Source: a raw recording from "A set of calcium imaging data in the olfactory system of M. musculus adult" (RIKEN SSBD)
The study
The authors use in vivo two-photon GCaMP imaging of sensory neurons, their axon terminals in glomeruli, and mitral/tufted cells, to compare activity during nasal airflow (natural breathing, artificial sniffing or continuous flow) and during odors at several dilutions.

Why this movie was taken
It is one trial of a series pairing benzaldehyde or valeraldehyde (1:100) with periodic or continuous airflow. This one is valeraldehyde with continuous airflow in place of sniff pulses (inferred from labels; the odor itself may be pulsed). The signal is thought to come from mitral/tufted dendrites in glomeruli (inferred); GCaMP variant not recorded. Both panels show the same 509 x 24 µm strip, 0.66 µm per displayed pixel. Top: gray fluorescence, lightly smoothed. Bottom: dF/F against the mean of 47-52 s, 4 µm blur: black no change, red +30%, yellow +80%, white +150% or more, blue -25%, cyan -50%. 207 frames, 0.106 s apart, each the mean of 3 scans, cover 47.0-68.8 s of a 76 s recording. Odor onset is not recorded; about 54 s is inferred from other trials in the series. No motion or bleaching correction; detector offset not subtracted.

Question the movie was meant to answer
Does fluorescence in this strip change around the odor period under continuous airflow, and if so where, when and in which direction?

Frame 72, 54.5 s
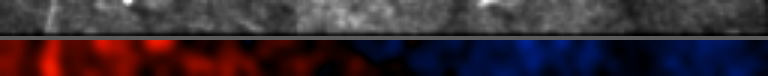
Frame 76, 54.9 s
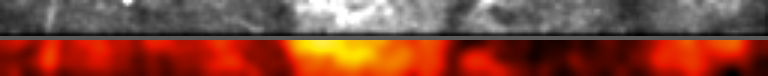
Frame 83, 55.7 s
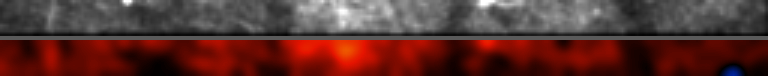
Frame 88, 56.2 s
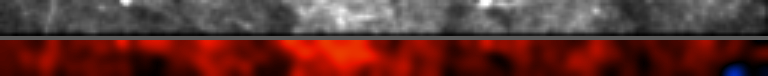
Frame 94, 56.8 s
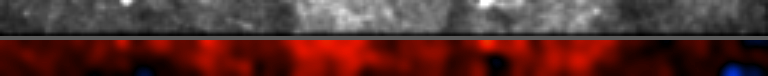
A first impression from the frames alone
Ten regular 0.6 s calcium cycles during the odor period although the flow is labelled continuous. Seen: neuropil calcium rises and falls about every 0.6 s from 54.5 to 60.5 s, with no comparable rhythm before or after. The far dim part is up at 57.2, 57.7, 59.5 and 60.1 s and near rest at 58.0-58.1, 58.7 and 59.8 s. Inference: the odor itself probably arrives in about ten timed pulses within steady flow. Continuous airflow would then remove mechanical rhythm at rest but not temporal structure in the odor, which changes what this condition tests. Odor-gated breathing or an intrinsic bulb rhythm that needs odor drive would also be silent at rest.

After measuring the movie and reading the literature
Odor under steady airflow pulses ten times
In four of four recordings labelled steady nasal airflow, the smell centre of a mouse brain brightened in ten evenly spaced pulses 0.6 s apart only while the odor was on, most likely because the odor itself was delivered in pulses, although the odor was never measured.

First, what could not be tested: no odor, valve, pressure or breathing trace and no blank trial exists. The rhythm is seen; its cause is inferred.

Mitral and tufted cells can be driven rhythmically by odor arriving in bursts or by the mechanical push of each sniff. Continuous nasal flow should remove the second. The reader noticed that glomeruli still cycled every 0.6 s during the odor.

The observation holds: ten cycles in 4 of 4 continuous-flow movies, two odors, in both left regions. In movie 148 all five regions fit 0.597-0.604 s, with 3-11% dF/F modulation during odor and at most 1.2% before or after. It is strongest at the left. Glomeruli differ in timing, and one right-hand glomerulus is nearly opposite. A clean ten in every region does not hold: simple peak counts range from 5 to 12 outside L and D, and D itself gave 11 in movie 145. Motion, saturation and repeated frames do not account for it. Blur and colour mapping act within frames; three-scan averaging could not plausibly produce the sniff period only during odor.

In 2 of 2 periodic-flow movies a resting rhythm of 9-11% is found in region R; in 4 of 4 continuous movies it is at most 0.5% there. The resting mechanical rhythm is absent while the odor-period rhythm remains.

Timed odor pulses explain this best (about 90%). The period equals that of the artificial sniff, and valeraldehyde cycles vary by about 0-2% by simulation. The amplitude-and-phase map of 148 matches the same odor under periodic flow (0.89), less so benzaldehyde under continuous flow (0.63-0.64) or clean airflow (0.58 and 0.23). Region R peaks at 0.17 s for valeraldehyde but 0.53-0.56 s for benzaldehyde, two trials each.

Some results go against a clean story. The 0.58 similarity leaves room for a mechanical contribution. Benzaldehyde cycles are less regular (about 5%), compatible with breathing as well as with changing response shape. Locking to the first rise does not exclude breathing, so I withdrew that argument. The airflow maps themselves agree only moderately.

This is probably the intended design. The likely source, Iwata, Kiyonari and Imai 2017, could not be read; a later paper describes its comparison with and without mechanical stimulation. The nearest paper I opened shows mitral/tufted cells following odor pulses at near-constant flow, and clean continuous flow gives no slow rhythm in rats. Nothing new of substance is left, only the caution that 'continuous' describes the air, not the odor.

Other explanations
1) Flow pulsing during odor (valve switching or suction): about 5% as main cause, about 20% as a contributor. For: similarity 0.58 with the 150 airflow map; R and B respond to airflow in 150 and also cycle here. Against: 0.23 with the 146 airflow map; odor-dependent phase in R; at rest in 150 all regions peak at nearly the same phase (0.20-0.24 s modulo 0.6) whereas here delays spread over 0.13-0.45 s. No blank trial.
2) The animal's breathing gating a constant odor: about 3%. For: a breathing-gated response would also lock to its own first rise, so alignment of trials to onset (r 0.96-0.98 in L and D) does not exclude it; timing scatter in benzaldehyde trials is compatible with about 5% variation. Against: period equals the artificial sniff in 4 of 4, ten cycles in 4 of 4, 0-2% variation in valeraldehyde trials.
3) Intrinsic odor-driven bulb rhythm: about 1%. Against: same period for two odors and large amplitude differences.
4) Motion, display, averaging or aliasing: under 1% (averaging argued, not tested on raw scans).
5) Wrong label: under 1%. No resting 0.6 s rhythm in 148, present in both periodic movies.

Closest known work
PMC9145232 (opened) is the nearest paper I opened: Coupling of mouse olfactory bulb projection neurons to fluctuating odour pulses. Same: odor pulses (2 and 20 Hz) with compensating air so flow stays about constant, blank controls, mitral/tufted cells follow the pulses more than constant odor. Differs: electrophysiology, self-breathing animals, no imposed continuous nasal flow, no glomerular imaging. Left as new: only the particular preparation and 1.67 Hz rate, probably already in the source.
PMC3027679 (opened), Courtiol 2011: continuous clean nasal flow never produced a slow bulb rhythm in 27 trials. Same as the silent rest here. Differs: rats, field potentials, no pulsed odor in that test.
PMC8127944 (opened in part): glomerular calcium activity structured by odor plumes; wide-field, natural plumes.
PMC7378796 (opened): sniff-locking seen in GCaMP6f; respiration-driven.
PMC12506969 (opened): airflow sensing; describes Iwata 2017.
Iwata et al. 2017 (no PMC id, not opened): probable source.

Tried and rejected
Alignment of repeats to their own first rise was first taken as support for commanded pulses; any stable rhythm starting at odor arrival would give it, so it is withdrawn and replaced by the cycle-timing test. Amplitude-only map correlation was replaced by amplitude-and-phase coherence, because amplitude alone matched benzaldehyde maps as well as valeraldehyde ones (148: 0.76-0.77 and 0.74). Lock to recording start: rejected, phase modulo 0.6 s differs between repeats (0.14 and 0.24 s; 0.23 and 0.44 s). Motion: shift estimates for 144-146 during odor are registration failures from brightness changes and were discarded. Sniff-clock continuity through the odor: held in 150, drifted in 146 (R 0.17, 0.08, 0.28, 0.20 s), so not used. Ten literature searches did not return the presumed source.

